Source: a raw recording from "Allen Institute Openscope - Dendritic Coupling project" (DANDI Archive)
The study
Awake, head-fixed mice, free to run on a wheel, watch Gabor-patch sequences and natural movies while two depths of a visual cortical area are imaged at once by dual-beam two-photon mesoscope. Mice were habituated to patterns that later sessions violated. The collection was made to ask whether coupling between apical dendrites and cell bodies depends on how well visual input matches predictions.

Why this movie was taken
It is one recording of many, not chosen for what it shows, with movies in their habitual forward direction. Female mouse 698808 (Rbp4-Cre;Camk2a-tTA;Ai93, 111 days), posteromedial visual area (PM). Layer 5 pyramidal neurons express GCaMP6f (brighter when calcium rises). Left: nominal depth 22 µm, aimed at apical dendrites; right: 327 µm, aimed at cell bodies. Bright cells can ghost between panels. Clip 0 to 50.11 s, 160 frames, each averaging 3 raw frames taken at 9.5 Hz; motion-corrected and denoised by the authors; fixed contrast set separately per panel. Scale not recorded. Movies: 'Touch of Evil' 0.7–9.7 s, 'flower' 10.7–19.7 and 20.7–29.8 s, 'Touch of Evil' 30.8–39.8 s, 'worms' 40.8–49.8 s, with 1 s blanks between. Recorded running speed is 0 cm/s throughout.

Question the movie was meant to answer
Which structures in each plane change brightness, when relative to the movies and blanks, and do changes in the two planes coincide?

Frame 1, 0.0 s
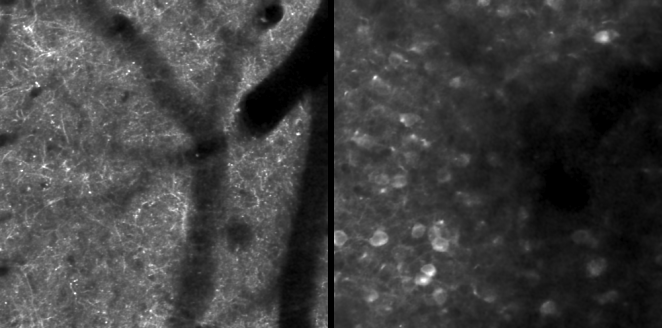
Layer 5 pyramidal neurons in this mouse's PM span two inputs: the cell body and basal dendrites sit deep, while an apical trunk carries a tuft up into layer 1. In other work, the tuft is a major target of long-range feedback and the soma is driven more by local and feedforward input. Spikes can travel back up the trunk, and dendritic calcium spikes can travel down to promote bursts, so tuft and soma may act together or separately. Filming both depths during familiar natural movies tests how tightly they co-vary; GCaMP6f reports the calcium that enters during spikes and strong dendritic depolarisation.

The mouse is stationary and the first movie is still 0.7 s away, so this is close to a pre-stimulus baseline. The shallow plane holds a dense mesh of thin dendritic segments and bright puncta, probably spines, varicosities or branches crossing the plane. Unlabelled blood vessels cut through it as dark channels. In the deep plane, several somata show a bright cytoplasmic ring around a darker nucleus, as expected for nucleus-excluded GCaMP. Cells are scarce and dim on one side, probably because the large surface vessels above absorb and scatter light there. One frame cannot separate active cells from those simply expressing more indicator.

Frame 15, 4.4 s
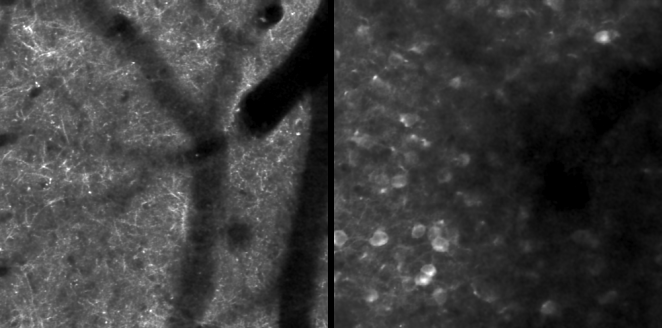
After the first movie starts at 0.7 s, a few layer 5 neurons fire briefly at different moments while most of the population stays near its resting calcium level. In the deep plane, one upper soma begins to brighten by 2.2 s, peaks at 2.5 s at nearly three times its resting level and has largely faded by 3.2 s. Two other somata, one near the lower edge, are brighter at 3.5–3.8 s. These rises and falls within about a second fit short spike bursts reported by GCaMP6f. Such staggered firing could follow successive movie features, but one presentation cannot exclude spontaneous activity: a lower cell bright at 0 s had already dimmed by movie onset.

In the shallow plane, a thin dendritic segment lights up along its length at 1.3–1.6 s, as a fine process in the deep plane flashes at 1.3 s, but neither can be traced to a parent cell. At 2.5 s a different tuft segment, at the upper edge, lights for a single frame just as the upper soma peaks. That fits a burst engaging soma and tuft together, though one coincidence without a visible trunk is weak evidence. The bright somata that look the same throughout are probably high expressers or have steady calcium.

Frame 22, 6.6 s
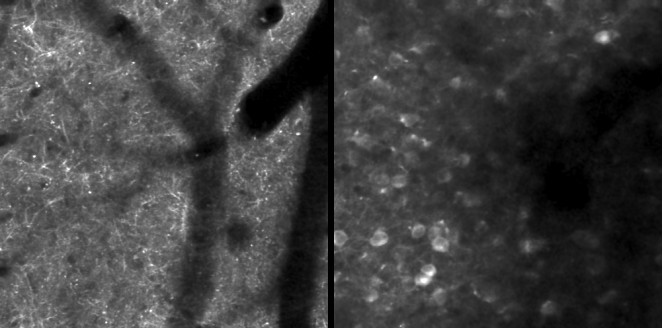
Layer 5 activity stays sparse through mid-movie, with one bright soma firing alone before several cells beside the vessel shadow become active together, nearly six seconds into 'Touch of Evil'. The lower soma of the bright touching pair brightens by nearly half at 5.4 s and is close to rest again by 6.0 s, so even the steadily bright cells are not silent, and a small cell among the upper neurons follows at 5.7 s.

The clearest event is an irregular structure at the lower edge of the shadow, a soma or a cluster of dendrites, which stays faint through 6.3 s and more than doubles within one frame at 6.6 s. A second structure above it begins to brighten in the same frame. So fast a rise fits a spike burst with calcium entry. A weak diffuse rise across about a third of the deep plane accompanies it, so the shared timing could mean common input, either from a movie feature or from spontaneous network activity.

The shallow plane shows only small fluctuations, with no comparable branch flash at 6.6 s. The matching spot there lies over a vessel, so a ghost is an unlikely source. Tufts of these cells may lie outside the plane, so this is not evidence of decoupling.

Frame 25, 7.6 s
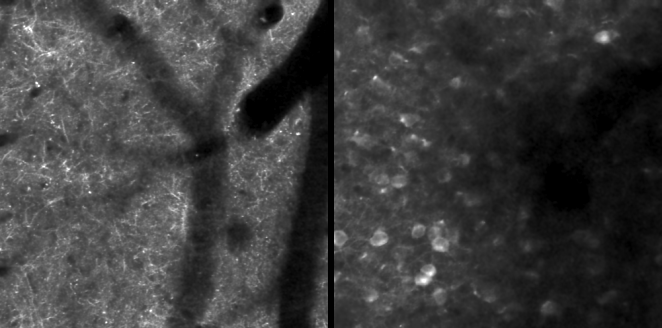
The layer 5 neurons beside the vessel shadow have ended their brief activity, and their calcium is returning toward rest. The lower structure stays bright through 6.9 s, drops sharply by 7.2 s and is only faint at 7.6 s. The one above it is brightest at 6.9 s, one frame after its neighbour was already bright, then also fades. Their overlapping responses could still reflect common input, but the events coincide only to within about 0.3 s.

A fall over a few hundred milliseconds fits a short spike burst followed by calcium extrusion and buffering, with GCaMP6f's own unbinding adding to the delay. 'Touch of Evil' is still playing, so the decline is not a response to movie offset; the drive was transient, perhaps a passing feature or spontaneous activity.

The bright somata farther from the shadow stay nearly steady. The tuft plane shows only slight fluctuations in its dendrites and puncta, with no clear rise and fall matching this deep event.

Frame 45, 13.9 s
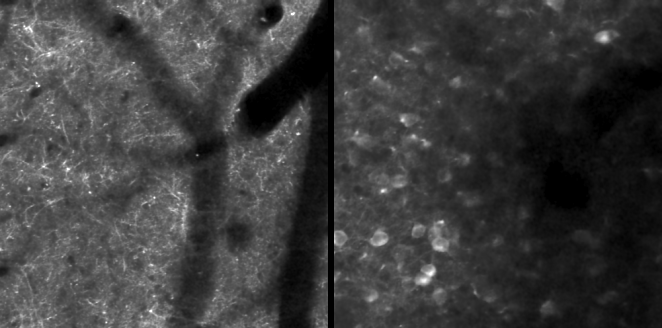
Layer 5 tufts now show strong, brief activity. At 8.5 s, still during 'Touch of Evil', several separate dendritic segments between and beside the surface vessels are lit along their lengths, and all are dim by 9.1 s. A deep soma at the upper edge of the vessel shadow, roughly below them, is bright at the same moment, peaks at 8.8 s and then fades. This could be one neuron's tuft and soma engaged together by a back-propagating burst or dendritic calcium spike. The branched shapes do not resemble a ghost of the soma, but no connecting trunk is visible.

Different deep somata brighten at about 9.1 s, 10.4 s and 11.0–11.7 s, spanning the movie's end, the blank and the onset of 'flower'. Their staggered activity shows no population-wide response to the transition. The strongest burst follows 1.6 s into 'flower': a soma cut by the upper edge of the deep plane roughly triples its signal at 12.3 s and exceeds the display range, while a compact structure among the upper cells flashes with it. Short tuft segments light in the same frame, well to one side of the edge soma, so the pairing is uncertain.

At 12.9 s two more segments near the lower edge flash without an obvious deep partner; their soma may lie outside this plane, or the event may be local. One presentation cannot separate visual drive from spontaneous firing.

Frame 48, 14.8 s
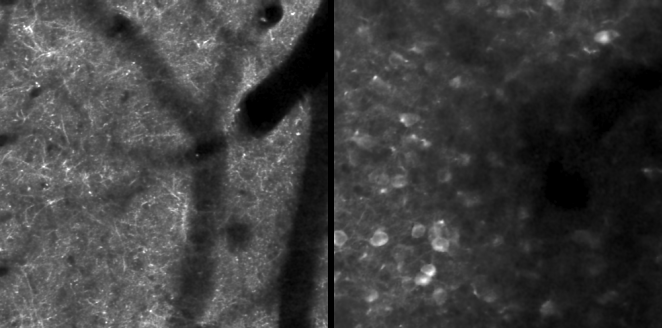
A layer 5 neuron in the lower cell cluster fires a brief burst about 3.5 s into 'flower'. Calcium rises sharply at 14.2 s in a round soma and most strongly in a compact spot at its upper margin, possibly an emerging dendrite or an adjacent cell. Both are dimmer by 14.5 s and near their earlier level by 14.8 s, while the neighbouring bright somata stay steady, so the burst is confined to one or two cells.

In the tuft plane, at least four separate dendritic segments light up in the same frame and fade by 14.5 s: a thin upright one, two below it and a forked one nearer the vessels. They surround the position of the active soma but do not overlie it, and they differ from it in shape, so a ghost is unlikely. Widely spaced branches sharing one sharp time course fit the tuft of a single neuron, since in V1 most layer 5 tuft signals are global and coincide with the soma [PMC6974354]. No trunk links them to this soma, so the pairing is still a guess.

By 14.8 s, a thin process beside the bright upper soma and a structure near the far edge brighten instead, so activity again passes between cells. A repeat near 24.2 s, in the second 'flower', would favour visual drive.

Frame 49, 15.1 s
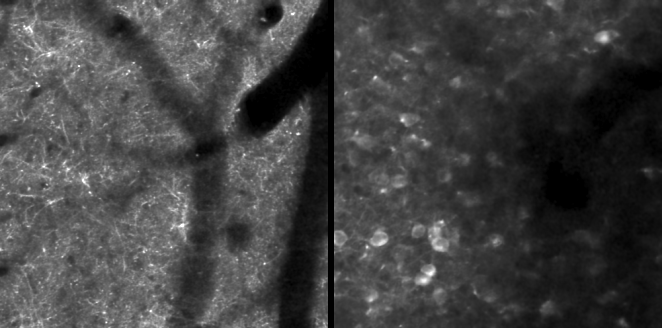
A population-wide rise in calcium begins in both planes about 4.4 s into 'flower', with a few layer 5 cells and tuft branches standing out above it. At 15.1 s about seven-tenths of the deep plane and over half of the shallow plane are brighter than usual, by roughly 10%, while the insides of the dark vessels do not change, so the signal comes from the tissue. Much of it is diffuse, as expected when many fine dendrites and axons too small to resolve become active together.

In the shallow plane, a short branched segment, a thin process to one side of it and a knot of dendrites along a vessel margin brighten far more sharply. The knot has short processes radiating from a bright centre, as expected where a dendrite enters the plane and divides.

In the deep plane, part of the lower cluster brightens and a small structure to one side of it, probably a soma, appears in the same frame. This small soma lies roughly beneath the vessel-margin knot, making the pair a candidate for tuft and soma engaged together by back-propagating spikes or a dendritic calcium spike. Their displacement and different shapes argue against a ghost, but no trunk links them, and so broad a synchrony makes chance pairings likely. The process beside the bright upper soma weakens.

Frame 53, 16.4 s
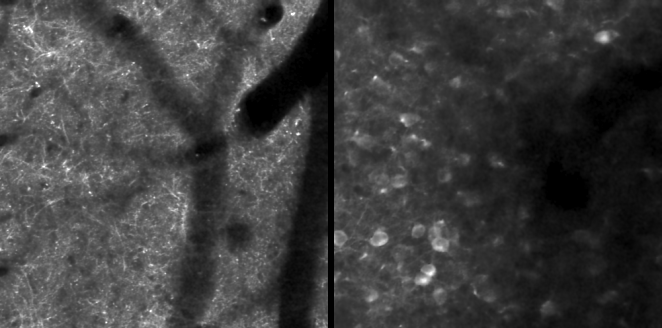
The population-wide calcium rise peaks and ends about 5 s into 'flower', and during it a long dendrite in the deep plane fills with calcium. At 15.4–15.8 s most of both planes is brighter, by up to about 14% deep and 9% shallow, and by 16.4 s both are back near their earlier level. A shared wave of about a second could be a response to the movie, a shift in arousal or a spontaneous network event; the mouse is not running.

The long process is faint near the edge soma at 15.4 s, lit along its length toward the upper bright soma at 15.8 s, and almost gone by 16.4 s. Shorter processes near its lower end brighten too. They are probably basal or oblique dendrites, since a vertical trunk would cross this plane as a spot. The apparent outward spread is far too slow for spike conduction; the near end probably just reached visible calcium first. The edge soma barely changes, so it may not be the parent.

Within the wave, cells still differ: a ring-shaped soma in the lower cluster peaks at 15.4 s with the upper soma, and a small cell nearer the vessel shadow peaks at 16.1 s. The tuft branches lit at 15.1 s have largely faded by 15.4 s, while their candidate soma lingers before dimming by 15.8 s. No clear tuft flash matches the long dendrite.

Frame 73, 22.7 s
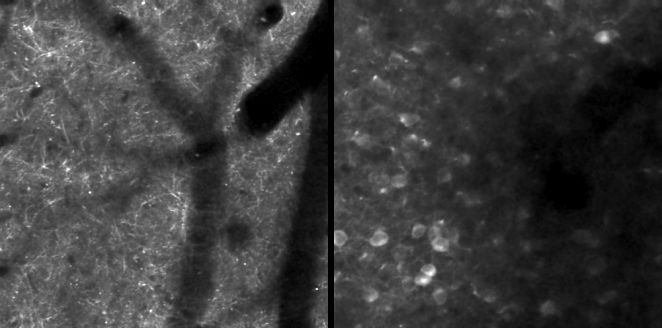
Layer 5 tuft branches fire two conspicuous events, one late in the first 'flower' and a larger one just after the second begins. At 17.3 s, about 6.6 s into the movie, segments near the lower edge light along their length while a cluster of beads brightens beside the vessel. The beads could be spines or varicosities on a branch just skirting the plane. No deep soma flashes clearly with it, so the source may be a cell outside the deep plane or local dendritic input.

In the blank, the lower-edge soma fires at 20.2 s, and the upper soma seen at 2.5 s fires weakly at 20.8 s, but neither offset nor onset draws a population-wide response.

At 21.1–21.7 s many branches around the large vessel and beyond it brighten together, strongest at 21.4 s, 0.7 s into the second 'flower'. A structure at the far edge of the deep plane, almost invisible before, rises and falls frame by frame with them. So many separate branches sharing one time course with a deep structure fit one neuron's tuft and soma engaged together, by back-propagating spikes or a dendritic calcium spike. The two lie apart, so this is not a ghost, but no trunk is visible. A small deep structure beside the lower cluster follows at 21.7 s. No matching tuft event was seen at 11.4 s, just after the first 'flower' began, which argues against simple visual locking.

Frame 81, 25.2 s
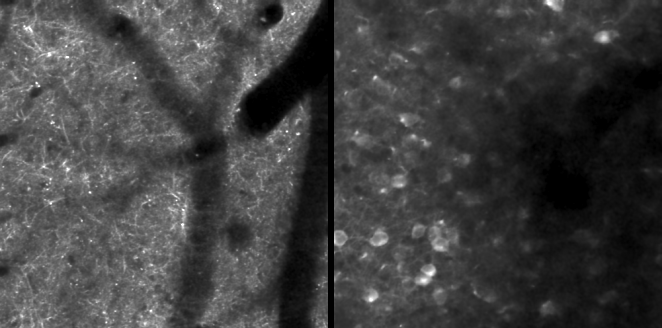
A layer 5 neuron at the upper edge of the deep plane begins firing strongly about 4 s into the second 'flower'. Its soma is faint through 24.6 s, brighter at 24.9 s and brighter still at 25.2 s. A rise over several frames suggests repeated spikes whose calcium signals summate. The same soma fired at 12.3 s, only 1.6 s into the first 'flower', so it is not locked to one moment of the movie. A soma near the lower edge fires twice, peaking at 24.0 s and again at 25.2 s with a dip between, so the two cells are recruited separately at first.

By 25.2 s about a third of the deep plane is slightly brighter, by some 5%. This is a weak echo of the population-wide rise seen 4.4–5.1 s into the first showing, at a matching point of the movie, so the shared part of the activity could be visually driven even though single cells are not.

The lower-cluster burst and paired tuft flash seen 3.5 s into the first 'flower' do not visibly recur at 24.0 or 24.3 s. Nor do the branches that flashed at 4.4 s return conspicuously. In the tuft plane, one group of puncta fades while others, including beads along the vessel, brighten by 23.6–24.0 s. These could be spines or boutons changing calcium, but a slight depth shift could swap them too. No whole-branch flash accompanies the upper-edge soma.

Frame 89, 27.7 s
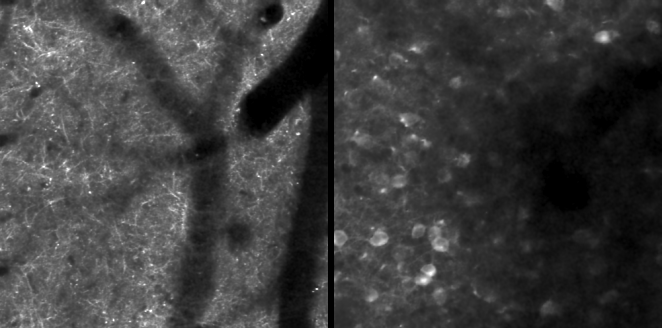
The weak population-wide rise ends and one layer 5 neuron in the lower cluster fires a sharp burst about 5.5 s into the second 'flower'. Its ring-shaped soma begins to brighten at 25.8 s, doubles at 26.2 s and has lost most of the increase by 26.5 s, while adjacent somata hold steady. This is the ring that brightened 4.4–4.7 s into the first showing, not the neighbouring cell that fired at 14.2 s. Its two bursts fall within about a second of the same point in the movie, so loose visual drive is possible, but precise locking is not.

In the tuft plane, a thin process between the vessels lights faintly at 26.2 s with a bright spot at its upper end and fades by 26.5 s. It is a different branch from those lit at 14.2 s and it did not flash with this cell in the first showing, so its pairing with the ring is unsupported.

The upper-edge soma peaks at 25.5 s and is much dimmer by 26.2 s, with a smaller second rise at 27.1 s, and the lower-edge soma declines too, consistent with calcium clearance once firing slows.

At 27.7 s, fine branches at the vessel margin and beads beyond the large vessel brighten as a cell at the upper corner of the deep plane appears. Their shared timing suggests common drive at most; the positions do not pair them.

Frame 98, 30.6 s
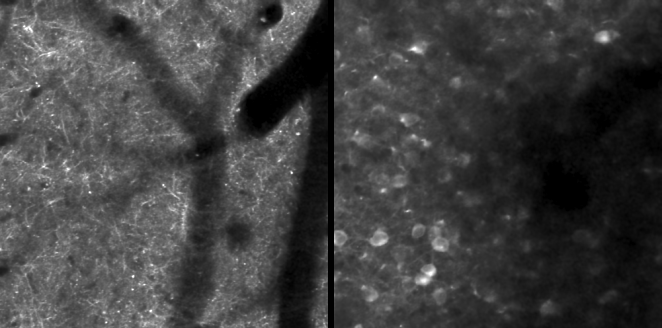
Two layer 5 neurons become active one after the other in the blank after the second 'flower', ending about two quiet seconds. A ring-shaped soma among the upper cells is barely visible through 29.6 s, bright at 30.3 s and already fading at 30.6 s, when the upper soma that burst at 2.5 s doubles its signal. The ring fits calcium in cytoplasm around the nucleus, and the quick rises fit brief spike bursts.

The movie ended at 29.8 s, so these could be offset responses or spontaneous firing. A diffuse rise of about 6% spreads over a third of the deep plane at 30.6 s, but the two earlier offsets drew no such change, so it is not a consistent offset response.

In the tuft plane, the vessel-margin branches lit at 27.7 s and the corner deep cell dim by 28.4 s, while the beads beyond the large vessel fade more slowly. At 30.6 s a thin segment near the vessel margin and scattered puncta brighten as the upper soma does, but the upper-edge tuft segment that lit with this soma at 2.5 s stays dark. The present burst is about half as strong. In V1, about 40% of layer 5 somatic events, mainly small ones, fail to reach the tuft [PMC6974354], so a weaker burst may simply not have invaded it.

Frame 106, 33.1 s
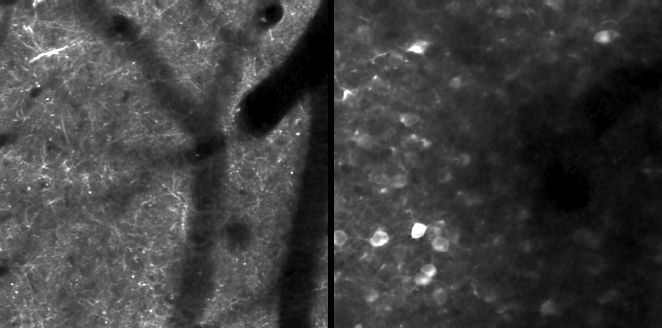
Several layer 5 neurons are recruited in the second 'Touch of Evil', after a first second with no population-wide onset response. A lower-cluster soma jumps in calcium at 32.1 s, 1.3 s into the movie, dips and climbs again to about three times its resting level by 33.1 s, with a thin process from its upper margin. The stepwise rise fits repeated spikes whose calcium summates. An adjacent soma brightens more gradually. The upper soma, partly faded by 31.5 s, recovers at 32.1 s and is very bright at 33.1 s. The same soma fired 1.5–2.1 s into the first showing, so visual drive is possible, but it also fired in two blanks, so the movie is not required.

In the tuft plane, a thick dendritic segment lights faintly at 32.1 s, weakens, then flashes at 33.1 s, and the upper-edge segment that lit with the upper soma at 2.5 s lights again. This repeat modestly favours soma–tuft coupling in that cell. A long deep process, leaving the upper soma and probably its dendrite, appears with them, as does a structure near the edge of the deep plane. The process runs close to the position of the thick segment, but the two are offset and both are bright; ghosts here are much fainter than their source, so neither is likely to be only a ghost of the other. Which of the active cells owns the thick segment cannot be told.

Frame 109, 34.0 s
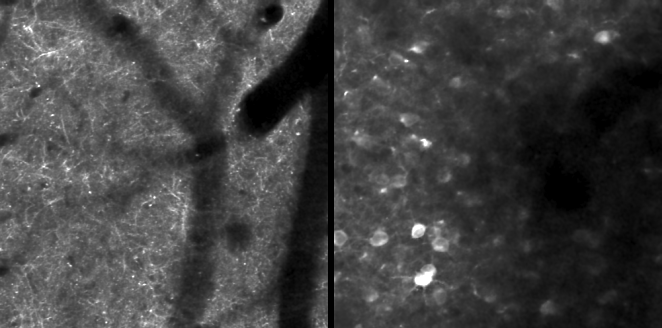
Three layer 5 cells burst together about 3 s into the second 'Touch of Evil', on top of a diffuse rise across half of the deep plane. In the bright touching pair, the lower soma's calcium rises at 33.7 s and climbs further by 34.0 s, when thin processes to its sides and below are lit too. These are probably basal dendrites filled by back-propagating spikes, and the stepwise rise suggests a burst that is still summating. This soma fired 4.7 s into the first showing, at 5.4 s, so its timing in the movie does not repeat.

The lower-cluster soma that jumped at 32.1 s falls through 33.4–33.7 s, then rebounds at 34.0 s as it fires again. A compact mid-field structure more than doubles in the same frame, and a small cell above the vessel shadow brightens. Synchrony within 0.3 s points to common input to these cells. The upper soma, by contrast, peaks at 33.4 s and is fading, so it is not part of this group.

In the tuft plane, the thick segment stays lit through 33.4 s and is mostly faded by 33.7 s, roughly with the upper soma. No new whole-branch tuft flash accompanies the three cells, although their tufts may lie outside the plane.

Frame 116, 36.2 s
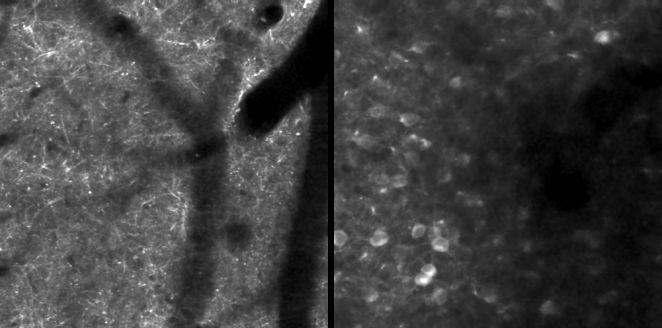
The layer 5 neurons that were firing at 34.0 s fall quiet together, and activity then appears in the tuft plane near the large vessel. In the lower pair, the bright soma dims by 34.4 s and settles by about 35.3 s, and the processes around it fade, as calcium is cleared after a burst. The lower-cluster soma above the pair and the compact mid-field structure also decline by 34.7–35.3 s.

Dendrites at the vessel margin flash at 34.4 s and weaken by 34.7 s. Back-propagation takes milliseconds, so a flash appearing while the lower neuron is already declining is unlikely to reflect that cell's initial burst. The same margin lit at 15.1 s, but the small soma that accompanied it then stays dark now, which weakens that earlier pairing.

From 35.6 s, branches near the upper vessels light up. At 36.2 s a long beaded process and puncta beside the large vessel are bright, probably spiny tuft branches, though layer 5 axons with boutons are possible. A small deep cell roughly beneath them brightens at 35.9 s, one frame before the branches peak, and is fading at 36.2 s. It is a possible partner, but it also brightened at 34.0–34.4 s, when these branches were not lit, so the case is weak.

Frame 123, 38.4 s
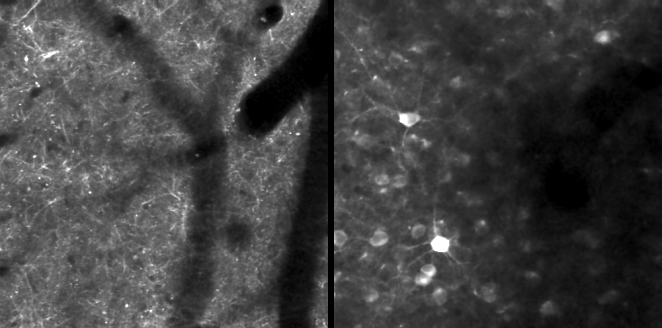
Two layer 5 neurons fire very strong bursts, one after the other, about 7 s into the second 'Touch of Evil'. One lower-cluster soma is a modest ring at 37.2 s; by 37.8 s its calcium exceeds the display range and its radiating dendrites are lit, and it stays so through 38.4 s. This probably reflects high-frequency firing, with back-propagating spikes loading basal and oblique dendrites. It is a neighbour of the cell that jumped at 32.1 s, not the same one. A second, upper soma, below the one that fired at 33.1 s, is quiet until 38.1 s, then it and its long, thin dendrites light within one frame.

In the tuft plane, the 36.2 s activity fades first. Two short segments light at 37.8 s as the lower neuron saturates, but they are gone by 38.1 s while it is still bright, so they are weak evidence of its tuft. Thick branches near the upper edge brighten at 38.4 s with the second soma. They differ in shape and position from it, so a ghost is unlikely, making this a good candidate for soma–tuft coupling, though no trunk is visible. One of them lies along the thick segment lit at 33.1 s, when this soma was quiet, so overlapping branches may be involved. Neither cell burst at the matching 7.7–8.4 s of the first showing, which weakens visual locking.

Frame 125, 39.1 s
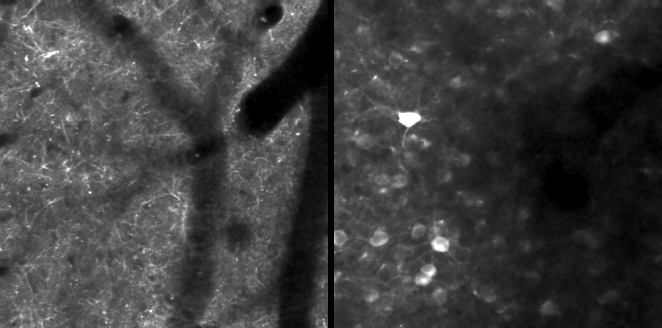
The upper layer 5 neuron reaches the peak of its burst as the lower-cluster neuron shuts down. The upper soma exceeds the display range at 38.8 s, when its dendrites are brightest, probably because back-propagating spikes have loaded basal and oblique branches. By 39.1 s those branches are dimmer while the soma stays saturated. Thin dendrites usually clear calcium faster because they have more membrane per volume, though saturation could hide a somatic decline. The lower soma starts to drop at 38.8 s and keeps fading, along with its dendrites, so its firing has slowed or stopped before the movie ends at 39.8 s.

In the tuft plane, a long process at the upper corner and the thick branches beside it are brightest at 38.8 s. By 39.1 s the process has lost most of its signal and the thick branches about half, alongside the upper neuron's basal dendrites. Branches at both ends of the cell rising and falling together fit one neuron whose soma and tuft are engaged by the same burst, with the thinner compartments recovering first. They differ in orientation from the deep dendrites, so a ghost does not explain them. A faint spot matching the soma's position at 38.8 s, about a sixth as bright, is probably a ghost.

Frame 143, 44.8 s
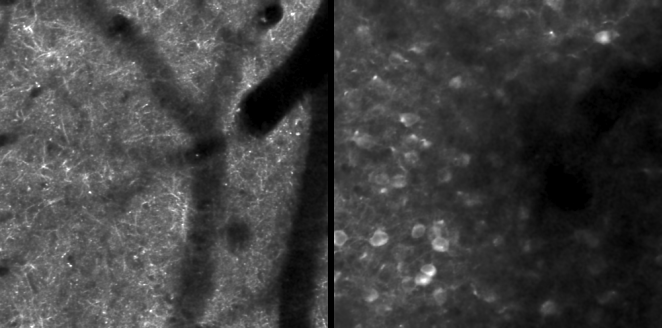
Layer 5 activity shifts from the upper neuron to a new set of cells and tuft branches in the blank, then subsides as 'worms' begins. By 40.0 s the upper soma has dropped below saturation and its dendrites have faded, as calcium clears. The compact structure just below it, which also fired at 34.0 s, now exceeds the display range, and a cell in the far lower part of the deep plane more than doubles its signal.

In the tuft plane at 40.0 s, two segments beside the small round vessel and a long process at the lower edge light together, rising and fading over the same frames as the far-lower cell and lying around its position. They are a candidate for that cell's tuft. Upper-corner branches, partly different from those lit at 38.8 s, brighten too. They rise as the upper soma declines, so they are unlikely to belong to it. The compact structure shares their timing now, but it fired at 34.0 s without them, so it is a doubtful partner; several tufts may share a network event.

Most of this is gone by 41.0 s. Through 44.8 s only small changes follow, such as a brief flicker of the upper-edge cell at 41.6–41.9 s and vessel-margin brightening at 43.8 s, so 'worms' evokes no visible population-wide onset response.

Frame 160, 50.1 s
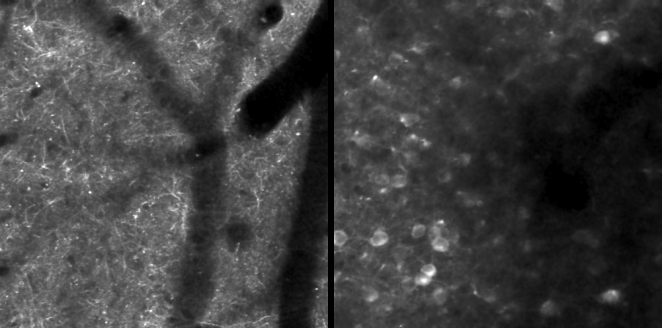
A population-wide rise returns 4.3–4.6 s into 'worms', and strong soma and tuft events follow it. At 45.1 s half of the deep and most of the shallow plane brighten by 7–10%. A bright soma near the upper far corner, steady until now, exceeds the display range from 45.4 s with its radiating dendrites lit, probably by back-propagating spikes; it is a different cell from the upper neuron of 38.4 s. Its dendrites dim by 46.3 s, before the soma.

At 46.0–46.6 s the lower-cluster cell that fired at 14.2 s bursts again, and the same set of separate tuft branches lights with it, now more strongly. An exact repeat 32 s later, in another movie, is strong evidence that these branches are its tuft and that soma and tuft were engaged together.

The upper-edge cell is bright at 47.3 s, and a mid-field ring-shaped soma and a compact upper structure at 48.2 s. The far-lower soma rises from 49.2 s, peaks at 49.8 s as the movie ends and is falling at 50.1 s, so this is no offset response. The round-vessel segments and lower-edge process that lit with it at 40.0 s rise and fall with it again, a second repeated pairing. Spikes travelling up, or dendritic spikes travelling down, could produce either; frames of 0.3 s cannot tell which.

